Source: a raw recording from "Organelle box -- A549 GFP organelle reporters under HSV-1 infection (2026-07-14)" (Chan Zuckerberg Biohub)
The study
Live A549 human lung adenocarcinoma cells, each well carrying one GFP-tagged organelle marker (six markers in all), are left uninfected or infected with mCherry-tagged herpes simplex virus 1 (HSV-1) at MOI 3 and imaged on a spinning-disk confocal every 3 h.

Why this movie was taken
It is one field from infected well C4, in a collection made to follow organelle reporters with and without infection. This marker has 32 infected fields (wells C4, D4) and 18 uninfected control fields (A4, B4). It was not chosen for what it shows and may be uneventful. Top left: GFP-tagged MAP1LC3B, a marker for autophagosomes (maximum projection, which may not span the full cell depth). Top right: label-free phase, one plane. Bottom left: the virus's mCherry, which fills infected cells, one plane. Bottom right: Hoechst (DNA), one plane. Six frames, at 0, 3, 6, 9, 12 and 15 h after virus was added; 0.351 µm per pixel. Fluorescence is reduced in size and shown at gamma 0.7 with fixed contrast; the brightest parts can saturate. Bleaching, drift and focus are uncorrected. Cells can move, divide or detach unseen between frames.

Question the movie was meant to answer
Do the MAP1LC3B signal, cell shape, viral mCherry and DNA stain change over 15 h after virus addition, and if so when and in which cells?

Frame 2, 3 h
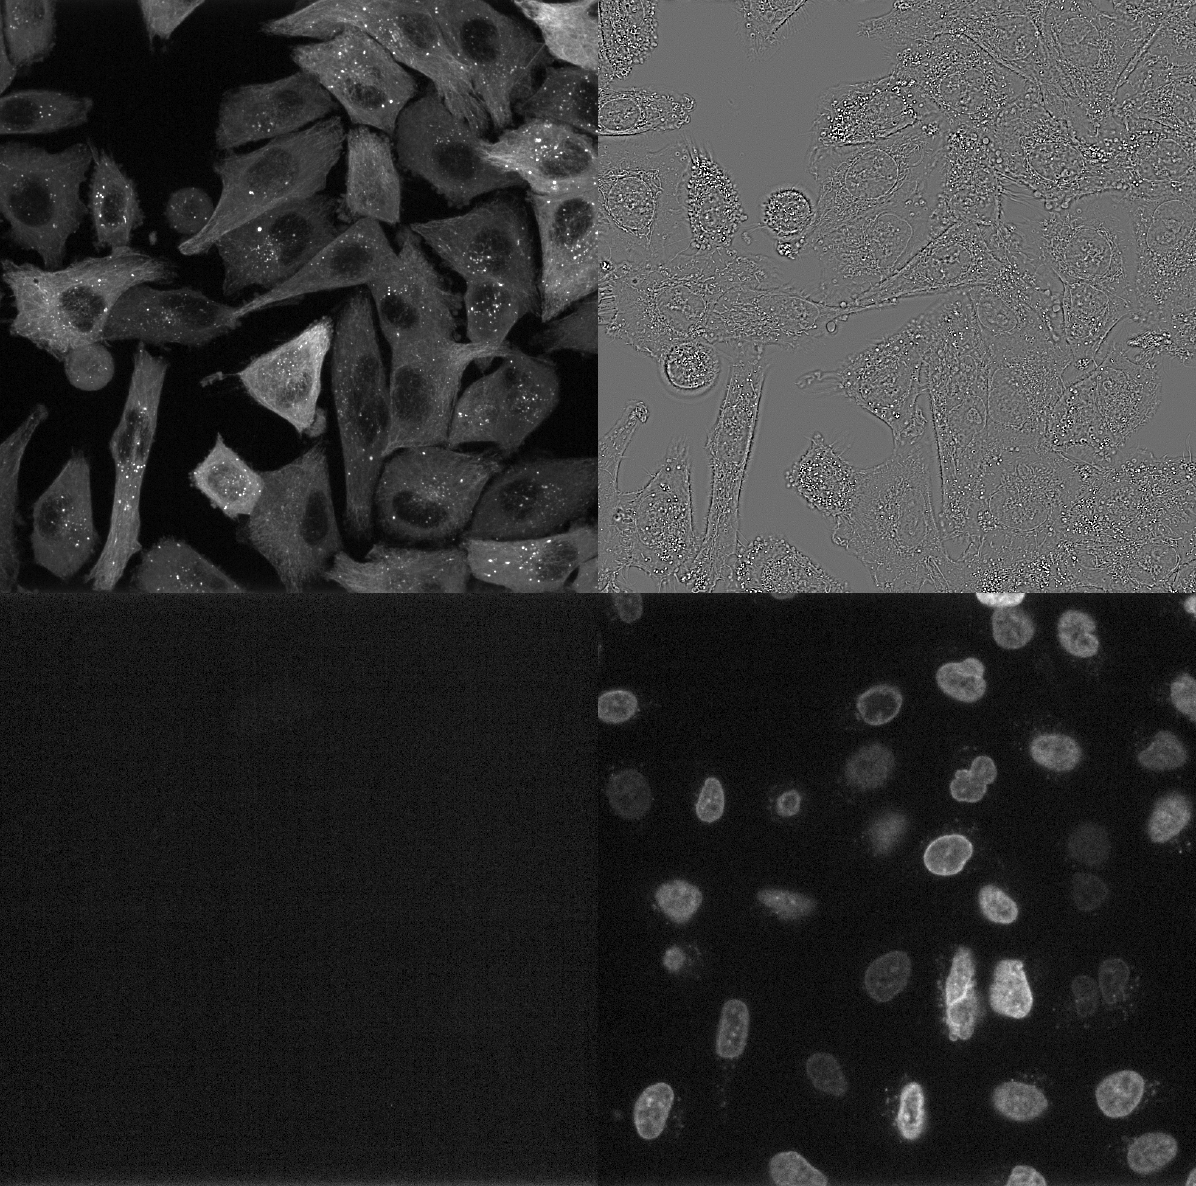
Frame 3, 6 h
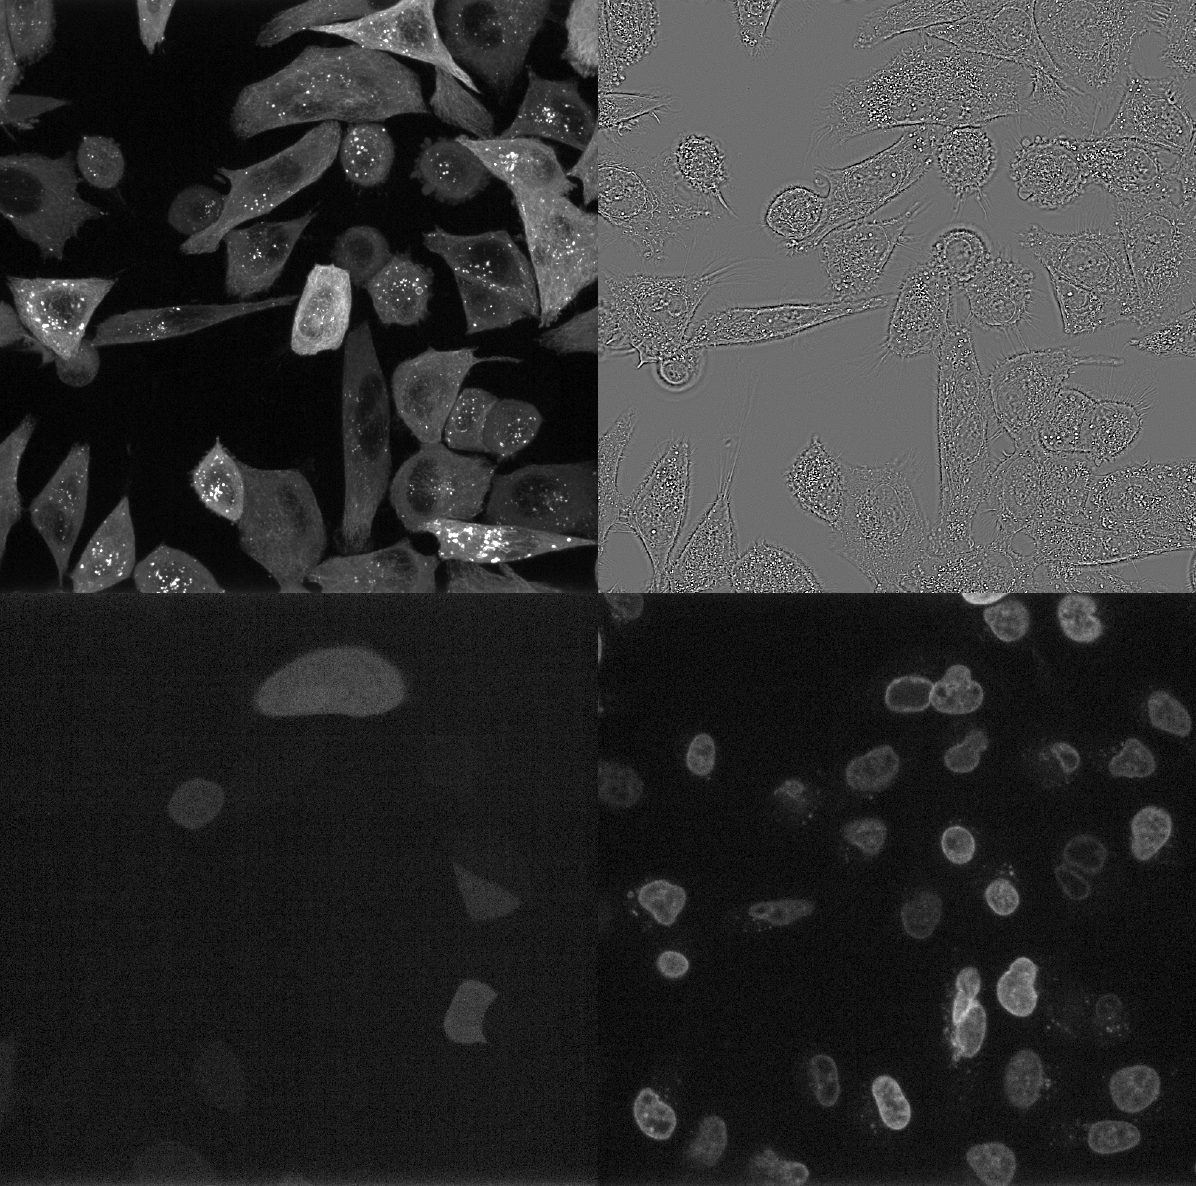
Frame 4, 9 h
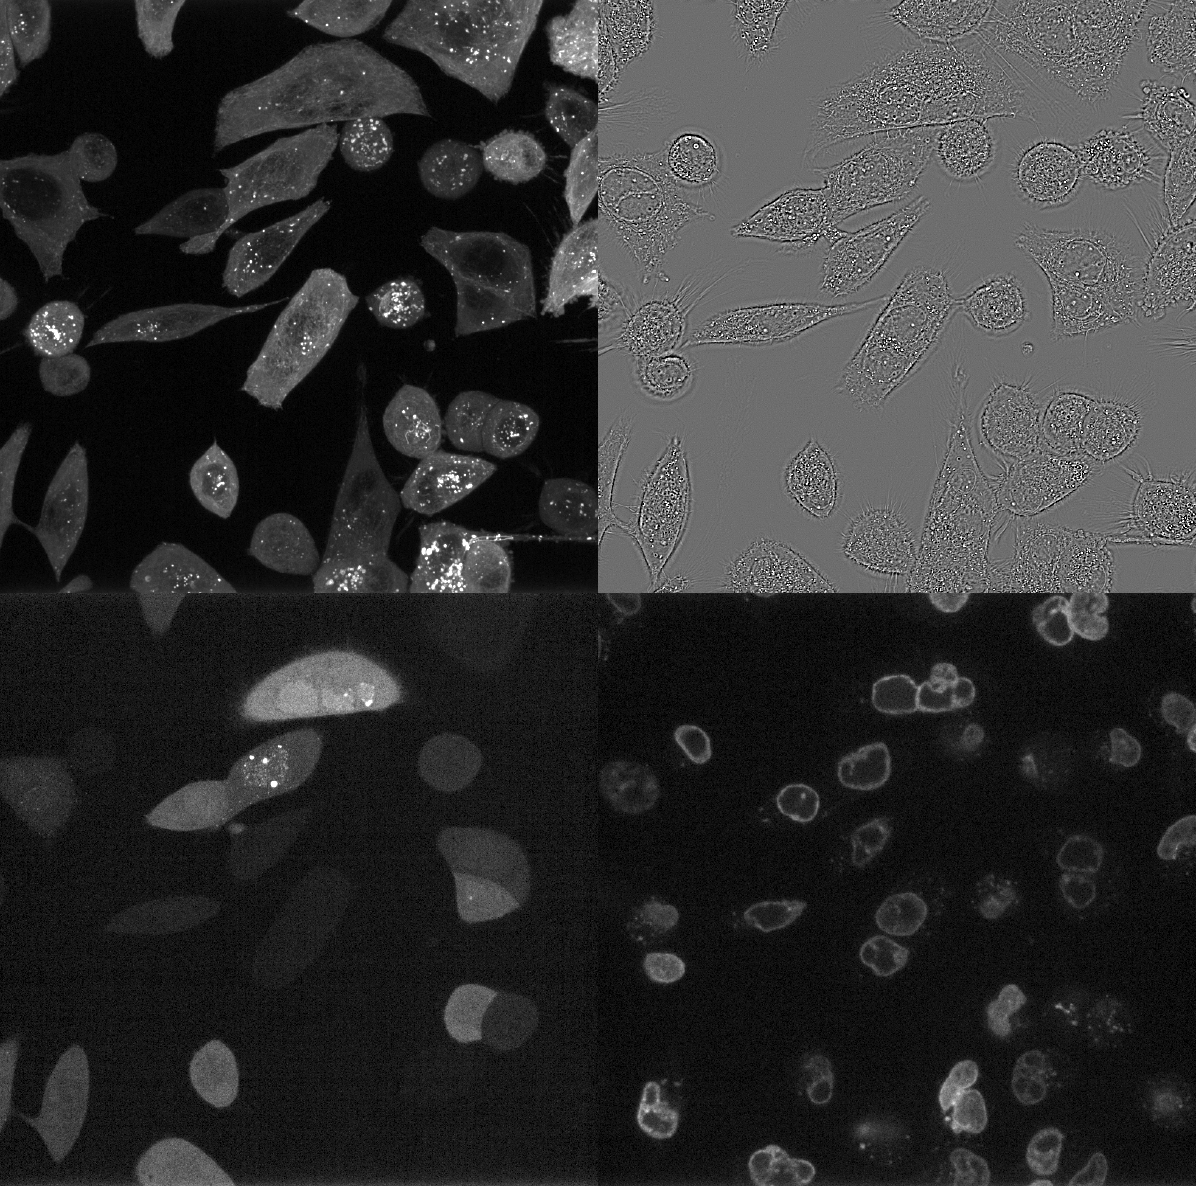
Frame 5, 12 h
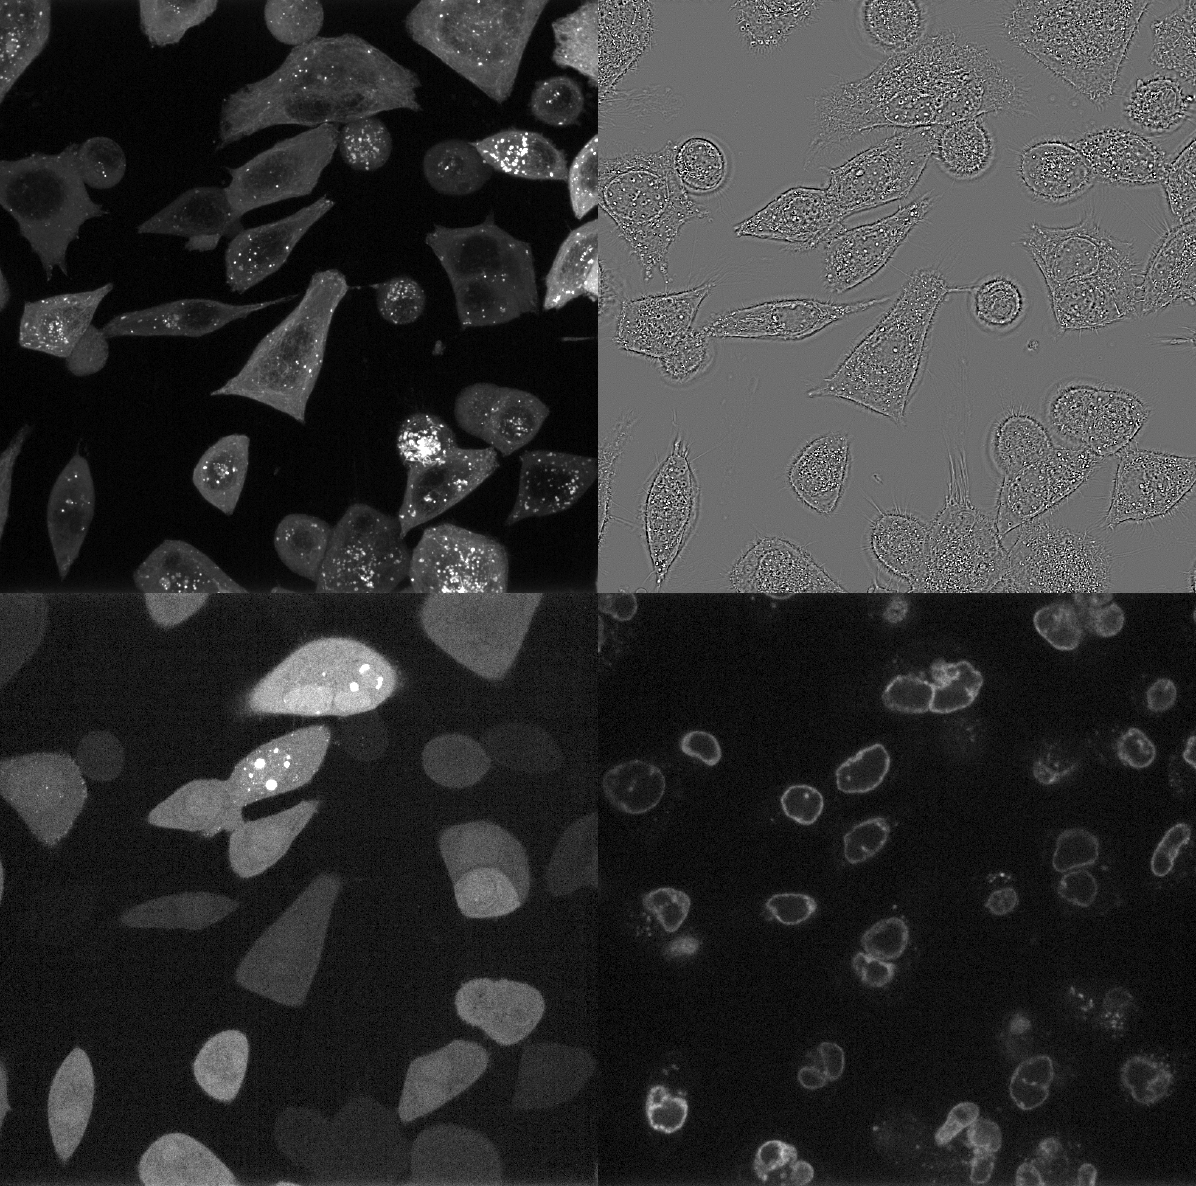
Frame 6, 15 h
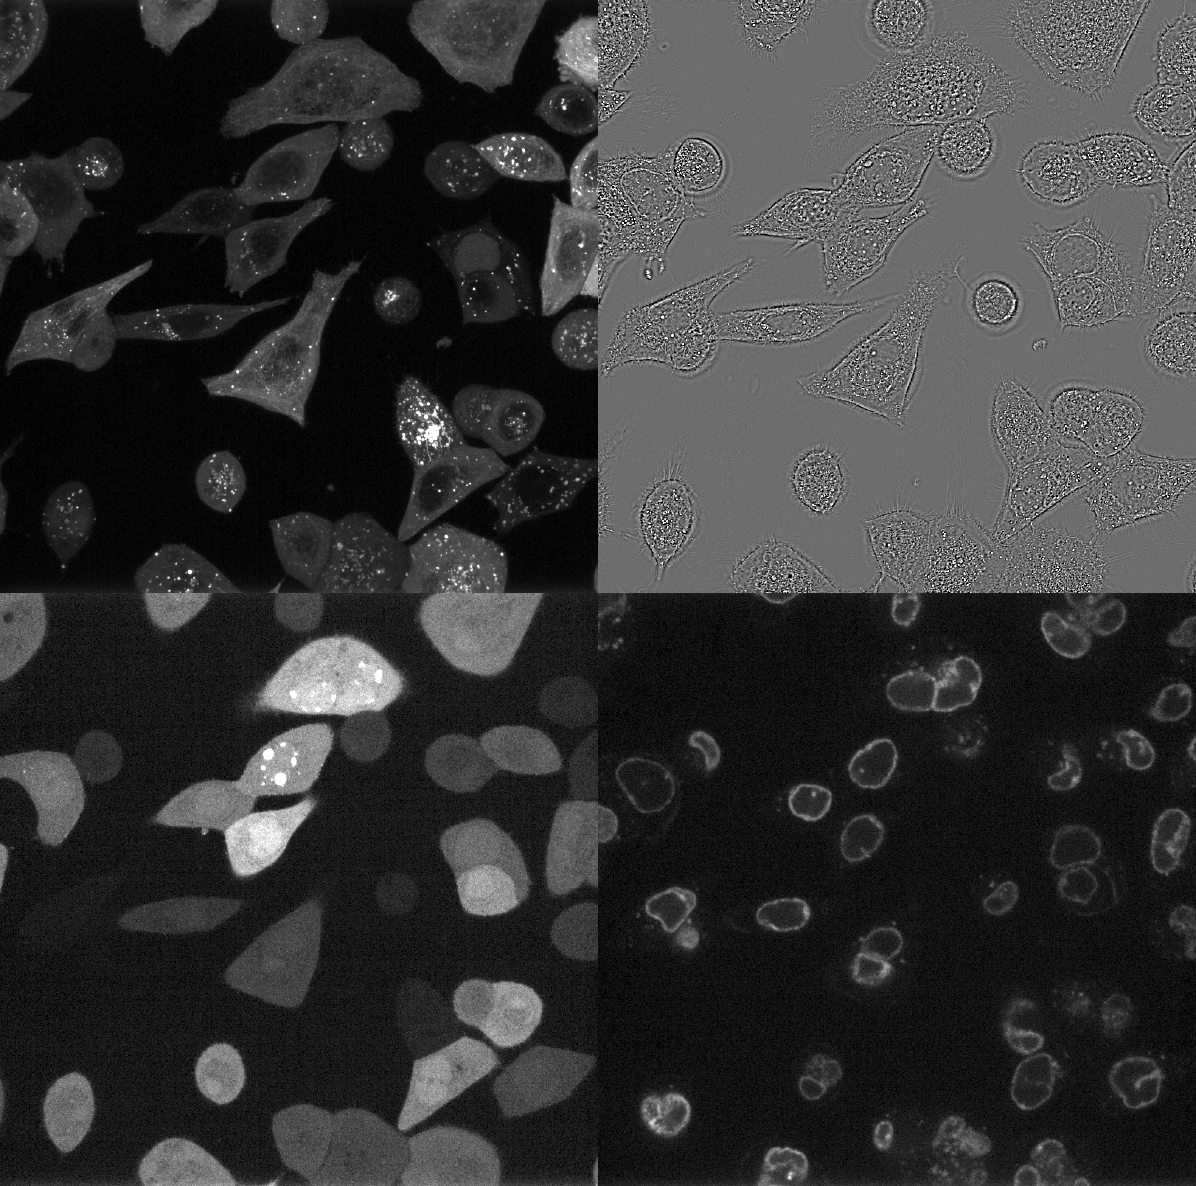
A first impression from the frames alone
Nuclear mCherry foci go from many and fine to few, large and round, in only two cells. Seen: bright mCherry foci lie over hollow nuclei at 9 h. By 12-15 h the fine ones are fewer and large round bodies dominate. Other bright cells, including the lower trio cell at 15 h, lack large foci. The background describes mCherry as filling infected cells, so foci are not expected from a free reporter. Inference: the tag may be on, or recruited to, a viral protein that forms condensates, capsid-assembly sites or late aggregates, with rounding and loss of small foci fitting coalescence or ripening. Their absence in equally bright cells suggests that brightness alone does not set the threshold.

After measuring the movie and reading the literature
Only some herpes-infected cells show red bodies
In 24 of 143 herpes-infected cells the red virus signal is not just an even filling but also forms specks or round bodies, mostly in the nucleus and often also at the cell edge, a pattern like the already described clumping of a red-tagged virus shell protein, though what carries the red tag was not tested.

What carries the mCherry is unknown: the record names no gene, and staining, sequencing, z-stacks and fast imaging cannot be done here. What follows is therefore description plus labelled inference.

Most infected A549 cells turn evenly red. A minority also form specks or round bodies: 24 of 143 marked cells in four fields from two wells have at least two, 14 have at least five. Two uninfected fields give none in 14 frames with a detector that finds 142-399 spots late in infected fields. In the main movie this minority is the upper cell and the one below it, plus one weak case, so 'only two cells' describes the field, not the infection. Foci are mainly nuclear: 133 of 190 lie in an approximate nuclear mask covering about half the cell area.

The claimed change from many fine to few large holds only in part. By eye the lower cell goes from dozens of specks to six to eight round bodies, and bright peaks rise 9, 22, 17 as faint nuclear ones fall 17, 12, 8. A second detector gives faint counts of 12, 32, 15, and diffuse signal rises. The upper cell goes the other way, with large foci increasing. Of 12 other focal cells, two clearly lose faint spots while bright ones increase; the largest body grew in 12 of all 14 windows. Growth of bodies is thus commoner than loss of specks. Single-plane imaging, gamma, clipping and image reduction could distort counts and sizes; they could not create foci confined to infected cells.

Foci do not depend on diffuse brightness (12/71 against 12/72; P = 0.49 without clipped cells). Most smooth cells in the main field have in-plane nuclei. The first reader was right that brightness alone sets no threshold.

Focal cells also carry more edge specks: 13 of 24 have two or more, against 4 of 119 others. Against this, 11 focal cells, including all three in the main movie, lack them, and shared borders cannot be assigned. The combination suggests capsids. Tagged VP26, the small capsid protein, is published as single capsids, grainy nuclei, then aggregates, now regarded as dead-end protein aggregates. I infer a capsid-type fusion behind the foci, and more weakly a mixture of genomes, since some VP26 fusion viruses revert; that reversion is to non-fluorescence, not diffuse mCherry. One virus aggregating variably remains a serious rival.

This is a new case of a known kind. Its use is as a caution: mCherry here may not be one uniform reporter, and its texture should be checked before intensity is read as infection level.

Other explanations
1. One virus with one structural fusion and variable stage or aggregation between cells: about 30%. For: heterogeneous, progressive aggregation in print. Against: very bright smooth cells (but 5 are clipped), no brightness dependence. Untested: genotype.
2. Fusion to a tegument, glycoprotein or replication protein: about 20%. For: bright junction line and textured nuclei in a D_4_4 pair; 30% of foci lie outside the nuclear mask. Against: large round intranuclear bodies are less expected.
3. Free mCherry trapped in viral or PML bodies or lysosomes: about 5%. Against: equally bright cells lack them; edge specks unexplained.
4. Artefact of imaging: below 5% for existence (0 spots in two controls), but considerable for counts and sizes, given one plane, gamma, clipping and size reduction.
5. For the size change: coalescence, dissolution, export of specks, masking by diffuse signal and plane shift cannot be separated at 3 h.

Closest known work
Nearest, opened: PMC3432071. Tagged VP26 in HSV-1 is seen as single capsids, grainy nuclei, or aggregates; aggregates mostly lack capsids; extent depends on tag, cell type and time. Same: morphology, 6-12 h timing, cytoplasmic specks. Different: known fusion, fixed cells for the time course, other cell types, no diffuse-only majority reported in the passages read.
PMC4664988 (opened in passages): review; assemblons are dead-end capsid-protein aggregates, including with fluorescent VP26 fusions; recombination and adaptive mutation of such viruses.
PMC5977239 (opened in passages): earlier VP26 fusions aggregate and some reverted to non-fluorescent virus; its own HSV-2 fusion gives nuclear, cytoplasmic and membrane-associated signal without aggregates.
PMC5138200 (not opened, abstract only): few HSV-1 genomes initiate expression per cell.
Left as new: A549 cells; the same cells followed at 3 h intervals; a 24 of 143 focal minority beside smooth cells, independent of diffuse level. All descriptive.

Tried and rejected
Noise-scaled whole-cell counts: threshold rises with diffuse signal, and boxes for the left and lower trio cells overlapped neighbours; those two discarded, cell A kept only with the second detector. Absolute grey cut-off for body size: merged with bright nucleoplasm at 12-15 h; discarded. Brightness threshold for foci: not found in three versions. Control spots: none. Monotone loss of fine specks as a general rule: not upheld. Purely nuclear location: not upheld.

